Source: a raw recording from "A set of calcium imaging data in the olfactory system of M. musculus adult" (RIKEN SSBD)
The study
In vivo two-photon GCaMP imaging of the adult mouse olfactory system (sensory neuron cell bodies, their axon terminals in glomeruli, and mitral/tufted cells), comparing activity during nasal airflow and during odors at several dilutions.

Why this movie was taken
It is one trial of a concentration series, with blank and other odor trials, in a living, tracheotomized mouse. Mitral/tufted cells of the olfactory bulb (dendrites in glomeruli, inferred) express GCaMP3, brighter when calcium rises. Odor: octylamine 1:100 (inferred from the file label). Artificial sniffing, one cycle per 0.6 s (inferred). Odor times were not recorded; onset near 55 s is an estimate from sampled trials of the series, and the end is unknown. Both panels show the same 509 x 24 µm strip (0.66 µm per displayed pixel, enlarged 3x). Top: fluorescence in gray, lightly smoothed. Bottom: dF/F against the mean of 48-53 s, 4 µm blur: black no change, red +30%, yellow +80%, white +150% or more, blue -25%, cyan -50%. 207 frames, 0.106 s apart, each the mean of 3 scans, cover 48.0-69.8 s of a 73 s recording. Detector offset not subtracted; no motion or bleaching correction.

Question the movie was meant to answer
Does mitral/tufted calcium change during this odor trial and, if so, when, where along the strip, in which direction, and is any change linked to the sniff cycle?

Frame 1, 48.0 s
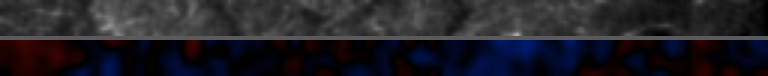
Mitral and tufted cells, the output neurons of the olfactory bulb, are between odors here but still under rhythmic airflow. Each usually sends one apical dendrite into a single glomerulus, where axons of sensory neurons sharing one odorant receptor release glutamate onto its tuft. Periglomerular and granule cells return inhibition, so an odor can raise or lower a mitral/tufted cell's activity. GCaMP3 reports calcium entering through voltage-gated channels and NMDA receptors, and it smooths spiking over hundreds of milliseconds. In other work, sensory neurons also respond to airflow itself, so the 0.6 s artificial sniffs may drive these cells without odor. Octylamine, an amine, will test whether odor adds to, suppresses or retimes that drive.

The resting fluorescence shows fine, felt-like neuropil crossed by darker gaps, probably dendritic tufts with boundaries or vessels between them. Calcium is near its pre-odor mean: the neuropil at the left end is slightly above it, while a stretch just right of the middle, roughly 300–385 µm along, is modestly below. Neighbouring glomeruli may therefore be at different points in their sniff-driven or spontaneous fluctuations, though one frame cannot separate that from noise or slight tissue movement.

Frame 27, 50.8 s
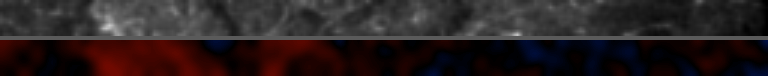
Before the estimated odor onset, mitral/tufted tufts in one probable glomerulus are already being driven in brief pulses, one for every inferred sniff, with no lasting change. The neuropil about 60–140 µm along peaks 7–14% above its mean at 48.4, 49.0, 49.6, 50.2 and 50.8 s, largely between its darker borders, and falls about 5–12% below it between pulses. Tufts at 150–290 µm pulse in step with it at roughly half to two-thirds the size, the left-end tufts more weakly, and those beyond 300 µm hardly at all.

The 0.6 s spacing is that of the inferred sniff cycle, with no cycle missed. That fits airflow-evoked sensory input followed by calcium clearance, perhaps helped by inhibition, although no sniff record confirms it. Cycle-linked tissue motion could contribute, but the sharp difference between neighbouring territories favours calcium. The earlier dip at 300–385 µm was transient: that stretch is above the mean at 49.0 s.

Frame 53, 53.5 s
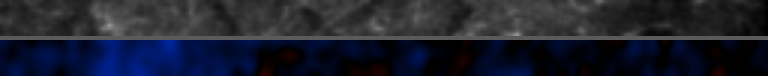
The mitral/tufted tufts keep cycling between brief excitation and recovery once per sniff period, still before the estimated odor onset and with no lasting shift. In the first probable glomerulus (about 60–140 µm), calcium peaks about 5% above its mean at 51.4, 52.0, 52.6 and 53.2 s and drops 10–17% below it at 51.1, 51.7, 52.3, 52.9 and 53.5 s.

The tufts at 150–300 µm follow the same beat, and their pulses vary in strength: at 53.2 s they reach 10–13% above the mean while the first glomerulus, climbing from a deeper low, only just exceeds its own. The two territories therefore share timing but differ in gain, as expected if one airflow rhythm drives sensory axons of different sensitivity. Because the reference average includes the peaks, these lows may be clearance between sniffs rather than active inhibition. Fine structures shift sideways by only a fraction of a micrometre, so lateral motion explains little, though movement in depth cannot be excluded.

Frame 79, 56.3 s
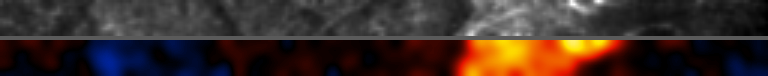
The mitral/tufted cells of one probable glomerulus have now been strongly excited, most likely by octylamine. Tufts about 305–410 µm along go from slightly below the pre-odor mean at 55.8 s to about 55% above it on average by 56.15 s, and about 50%, locally near 80%, at 56.3 s. Fine processes brighten in place and the rise stops at the dark gap on the left and the oblique border on the right, so tissue motion cannot explain it. Receptor-matched sensory axons are probably releasing glutamate onto these tufts together, opening NMDA receptors and driving spikes that open calcium channels. Tufts along the upper right edge rise most.

Before this, the first glomerulus keeps its 0.6 s beat, peaking about 5–12% above its mean at 53.8, 54.4, 55.0 and 55.5 s. The burst arrives where the next pulse is due, so the first effective sniff of odor probably triggered it. At that moment the first glomerulus fails to pulse and stays about 8–13% below its mean from 55.9 to 56.3 s. It is no deeper than its pre-odor lows, but a missed beat is new here; withdrawn sensory drive or inhibition could cause it.

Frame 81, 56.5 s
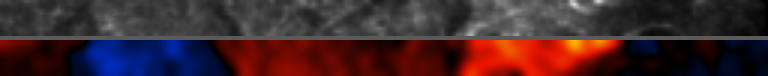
The mitral/tufted tufts of the responding glomerulus are already shedding calcium, so their first strong excitation looks like a short burst rather than a plateau. Within 0.2 s they fall from about 50% above the pre-odor mean to about 30% on average, still with the same borders and the strongest signal along the upper right edge. Drive has probably weakened as the sniff ended or inhibition arrived, letting pumps and buffers outpace new entry.

Neighbouring tufts move differently. Those at about 150–300 µm stay near their mean until 56.4 s, then rise together by roughly 10%, while the first glomerulus deepens to about 15%, locally 25%, below its mean up to the oblique dark border between them. Such opposite changes argue against a shared brightness shift. The low is no deeper than a pre-odor trough, but it now fills a whole sniff period without a pulse, which no earlier cycle did. That makes an odor-linked loss of sensory drive or inhibition more likely than ordinary clearance, without separating the two.

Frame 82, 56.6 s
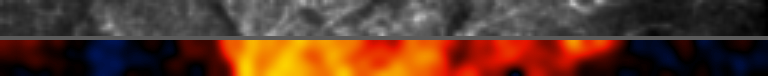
A second group of mitral/tufted cells has fired, later than the first and much more abruptly. Tufts at about 150–300 µm jump from about 10–15% to roughly 45–60% above the pre-odor mean within 0.1 s, far beyond their pre-odor pulses, so octylamine is the likely cause and the small rise at 56.5 s now looks like its beginning. So steep a rise across the whole group suggests synchronous spiking or a shared glutamate-driven burst. The gain is strongest at 155–205 µm and weaker from about 235 µm rightward.

Meanwhile the tufts at 305–410 µm keep clearing calcium, down to about 25% on average. The two onsets lie just under 0.6 s apart, about one sniff period, so the second group probably needed one more sniff of odor, through lower receptor sensitivity or early inhibition. The first glomerulus recovers to about its mean, which argues against inhibition that lasts beyond the missed cycle.

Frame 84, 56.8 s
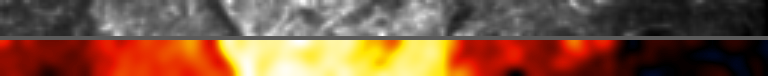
The octylamine response is now recruiting a third population. Mitral/tufted cells of the first glomerulus (about 60–145 µm) swing from near or slightly below their mean to about 25% above it by 56.7 s and roughly 35–40%, locally more, by 56.8 s, beyond their pre-odor pulses. Their earlier low was therefore brief, but it outlasted a normal between-sniff trough: the last pulse peaked at 55.5 s, so one beat was lost before this larger one arrived. Signal dips at the oblique border before climbing again, so light spreading from the brighter neighbour cannot explain it all.

That neighbour (150–300 µm) keeps gaining calcium, to about 90–125%, with a smaller step after 56.7 s, as entry slows or GCaMP3 catches up. Most of its weaker part has caught up except a patch near 235–265 µm, which weakens the case for two glomeruli.

Tufts at 305–410 µm hold near 20–25%, their clearance slowed.

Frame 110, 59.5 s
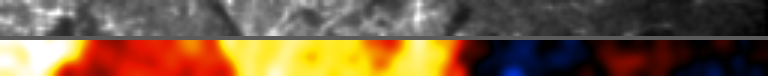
Octylamine now drives a fourth mitral/tufted population, late but strongly. Tufts in the left-end neuropil (0 to about 50 µm), only about 15% elevated at 56.8 s, reach roughly 70% above the pre-odor mean by 57.2 s and about 125%, with a core at 150% or more, by 57.7 s, then stay there through 59.5 s. Their fine processes brighten in place behind a sharp border. They hardly pulse, so calcium entry probably continues between sniffs or clears slowly.

The other two active groups beat once per sniff period. The first glomerulus climbs cycle by cycle, with peaks of about 50, 52, 58 and 64% at 57.4, 58.0, 58.6 and 59.2 s and troughs rising from 13 to 30%. The tufts at 150–300 µm stay near 100–145%, pulsing slightly earlier in each cycle, and their troughs deepen as the plateau fades. Odor thus enlarges the sniff-paced drive rather than replacing it.

The earliest responders, at 305–410 µm, are near their mean by 57.7 s and about 5% below by 59.5 s, supporting a transient burst. Adaptation or inhibition could terminate it; the shallow dip does not distinguish them.

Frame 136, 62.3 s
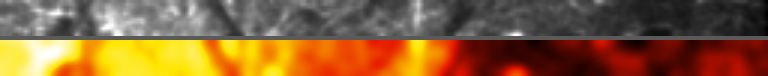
The octylamine response is dividing: the tufts at 150–300 µm are losing drive while the first glomerulus is pulsed more strongly with each sniff, and a fifth population appears. The first glomerulus peaks at about 70, 78, 85, 87 and 85% at 59.8, 60.4, 61.0, 61.7 and 62.3 s, its troughs rising from 30 to about 59%. In step with it, tufts at 150–205 µm still peak at 113% at 61.6 s, but their troughs sink from about 100 to 55% and their next pulse, at 62.2 s, reaches only about 75%. The left-end population also eases, to about 110%. Weaker sensory drive, perhaps because odor is ending or receptors are adapting, or inhibition could explain these losses.

Dim neuropil near 455–505 µm, unmoved until now, gains nearly 20% within about 0.3 s of 61.8 s and holds it, while tissue just to its left does not change. That is small but far beyond its earlier fluctuations, so another glomerulus is probably being recruited, possibly as odor falls. The earliest responders return from slightly below their mean to about 10% above it. A spot near 340 µm brightens at the strip's edge and stays bright; calcium or movement could explain it.

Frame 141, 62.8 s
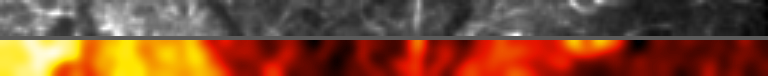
The earliest responders fire again while the tufts at 150–300 µm lose their drive. Mitral/tufted tufts at 305–410 µm go from about 10% above their mean at 62.4 s to about 40% by 62.6 s, reaching roughly 80% along the same upper right edge as before, then begin easing. Fine processes brighten within the same borders, so this is renewed calcium entry rather than motion, and their long quiet period was not permanent adaptation. An odor-off response, release from inhibition or another effective sniff could each explain it; other mitral/tufted cells are known to signal falling concentration [PMC6397952].

The tufts at 150–300 µm fall from about 45–65% to 10–25%, probably clearance with little new entry. The first glomerulus falls from about 85% to 48% at 62.6 s, then rebounds to about 70% by 62.8 s, but this trough comes 0.74 s after the last one instead of 0.6 s, so its pulses have slipped later. The left-end population stays above 100%, so any loss of odor drive is not uniform. The new rise near 455–505 µm shrinks to about 13% but does not return to baseline.

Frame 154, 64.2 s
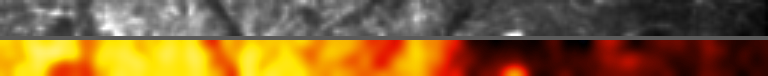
The mitral/tufted tufts at 150–300 µm are driven again, in pulses that grow with each sniff. Strongest at 155–205 µm, they peak at about 35, 55 and 75% above the pre-odor mean at 63.0, 63.7 and 64.2 s, with troughs of about 15 and 30% between. Fine processes brighten across the group up to the dark gap near 305 µm, so this is shared calcium entry. Their earlier decline therefore need not mark the odor's end: renewed effective sniffs, release from inhibition or an odor-off rebound all remain possible.

The first glomerulus stays strongly driven, peaking near 80–90% at 62.9, 63.6 and 64.1 s with lows near 55–60%. The tufts at 150–300 µm now peak about 0.1 s after it, having led it slightly during their strongest response, and roughly a quarter of a second later in the cycle than before odor, assuming the sniffs themselves kept time. Such a phase shift suggests a changed balance of odor and airflow drive or local inhibition.

The earliest responders decay to about 10% above their mean by 63.8 s, another transient burst. The left-end population eases but remains about 80% elevated.

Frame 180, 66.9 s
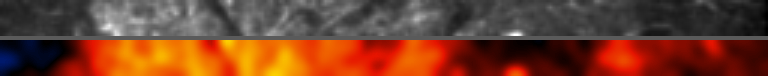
The left-end mitral/tufted population has now lost its octylamine drive, while its neighbours keep responding. Its calcium falls from roughly 80% above the pre-odor mean to about 20% by 65.6 s and about its mean by 66.9 s, with only small sniff ripples on the way, as if clearance now outpaces a fading input. Having joined last, these tufts may belong to a less sensitive glomerulus that drops out as odor wanes; adaptation or inhibition remain possible. The final low is within the pre-odor range.

The first glomerulus and the tufts at 150–300 µm keep beating once per sniff period. The first glomerulus swings between about 50 and 80%; the tufts at 155–205 µm swing between about 50 and 95%, peaking slightly later in each cycle. Steady peaks over four beats mean that sniff-paced input still matches clearance, with no decay yet.

The earliest responders stay about 6–14% above their mean. Beside them, a patch around 400–425 µm climbs slowly from about 16 to 31%, without clear pulses, unlike any burst so far. Slow calcium accumulation in a different cell or process could explain it; the strip is too narrow to assign it to a glomerulus.

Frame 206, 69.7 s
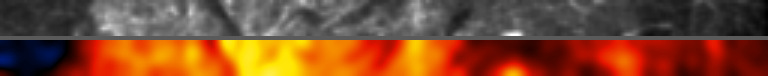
The octylamine-recruited populations remain sharply divided at the end of the movie: two still beat strongly with the sniff period, while the left-end tufts are silent. The tufts at 150–300 µm, especially 150–205 µm, peak at about 85–95% above the pre-odor mean at 67.2, 67.8, 68.4, 69.0 and 69.6 s; the first glomerulus peaks with or just before them, its pulses shrinking from about 70 to 60% and its troughs from 44 to 35%. Fast falls and recoveries in every cycle imply renewed calcium entry, most likely sniff-driven glutamate input, now slowly weakening in the first glomerulus.

The left-end tufts stay only about 3–5% below their mean on average, within their pre-odor range, but their weak pre-odor pulses have nearly vanished. That suggests lost airflow drive or inhibition after the odor response rather than a deep undershoot. The earliest responders show no third burst, the patch at 400–425 µm climbs slightly further, to about 38%, and the neuropil near 455–505 µm remains about 15% elevated. With the main pair still elevated some 14 s after the estimated onset, the movie does not show the response ending.

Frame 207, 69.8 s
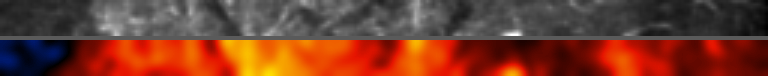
The two populations still responding, the first glomerulus and the tufts at 150–300 µm, shed calcium together in the falling phase of another sniff-paced pulse, as clearance briefly outpaces entry. Within 0.1 s the first glomerulus drops from about 50 to 35% above the pre-odor mean, and the tufts at 150–205 µm from about 75 to 58%. Fine processes at the first glomerulus's left border dim without shifting, and the left-end tufts stay about 5% below their mean, so neither motion nor a strip-wide brightness change explains the drop. Peaks at about 69.5–69.6 s make this the expected descent toward the next trough, not evidence of final decay.

Overall, octylamine probably excited four populations strongly and a fifth weakly, with different latencies and durations: one burst twice, one fired late and then fell silent, and two were still elevated at the end. Those two pulsed at the sniff period through nearly every cycle, although no sniff record confirms the link. The first glomerulus lost one pulse as the odor response began; whether inhibition or lost input caused it is not established.

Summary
Mitral and tufted cells receive glutamate from receptor-matched sensory axons in glomeruli, while local interneurons inhibit them. GCaMP3 reports their calcium as a slow, smoothed trace of activity. From 48 to 55.6 s, probable tufts pulsed once every 0.6 s, by about 10% around the mean in the first glomerulus and less elsewhere, as expected for airflow drive.

Four neighbouring populations, probably separate glomeruli, were then recruited within about 1.5 s. Tufts at 305–410 µm rose from 55.9 s and peaked at 56.15 s; those at 150–300 µm rose at 56.5–56.6 s, the first glomerulus (60–145 µm) at 56.7–56.8 s and the left-end tufts by 57.2 s. The earliest responders were near their mean by 57.7 s, then burst again at 62.5–62.8 s. A fifth, weak response began near 455–505 µm at about 61.9 s, and a patch at 400–425 µm climbed slowly to nearly 40%. The left-end tufts reached about 130% (over 150% at their core), stayed elevated for several seconds, and were back at their mean by 66.9 s. The middle two populations pulsed every sniff period and were still elevated at 69.8 s, so the movie does not show full recovery.

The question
Largely answered. Calcium clearly increases, from 55.9 s, across most of 0–410 µm, in distinct territories with different time courses (56.3, 59.5, 64.2 and 69.8 s). The series' blank trial shows only sniff-sized fluctuations within about 25% of the mean and no such response, so odor is the likely cause, although valve times were not recorded. One decrease is supported: the first glomerulus loses its pulse near 56.1 s and averages about 12% below its mean for that cycle, below any pre-odor cycle; three other odor trials of the series show a deeper early dip there and the blank does not. Whether inhibition or reduced sensory input causes it is open; elsewhere, suppressed mitral/tufted calcium nearly always accompanied reduced glutamate input [PMC8059884]. The late left-end level, 3–5% below the mean, is no lower than in the blank. Sniff linkage is strong: the first glomerulus pulsed in 35 of 36 cycles at about 0.6 s, before, during and after the main response. Without a sniff record, the tie to airflow itself is still inferred.

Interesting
1. Odor shifted the timing of the pulses. After about 63 s, pulses came later in the 0.6 s cycle than before odor, by roughly 0.25 s at 150–300 µm and 0.17 s in the first glomerulus, while the blank's timing held and the weakly responding right end stayed near its pre-odor phase. The shift is clear if sniffs kept time; a changed mix of odor and airflow drive, or inhibition, is a guess. Record airflow alongside imaging of sensory axon terminals.

2. The earliest responders fired two bursts about 6.4 s apart, while neighbours stayed active. In the 1:8100 trial the same tufts stay strongly active, pulsing, from 55.2 to about 61.5 s, so the strong odor seems to cut the response short. In other work glutamate input becomes highly adapting at higher concentrations [PMC8059884]. The second burst, and the fifth response just before it, may be odor-off effects, since late events also appear at 61–62 s in other odor trials. Their cause is a guess. Vary odor duration with recorded valve times, and block GABA receptors locally.

3. The left-end tufts responded last and among the most strongly, then lost even their small airflow pulses, which the blank keeps. Adaptation of their sensory axons or lasting inhibition could explain this. The loss is moderately certain, its cause unknown. Recruitment from 305–410 µm toward the left end is not a fixed spatial order: at 1:300 the first glomerulus joins after the left-end tufts. Use repeats and longer recordings.

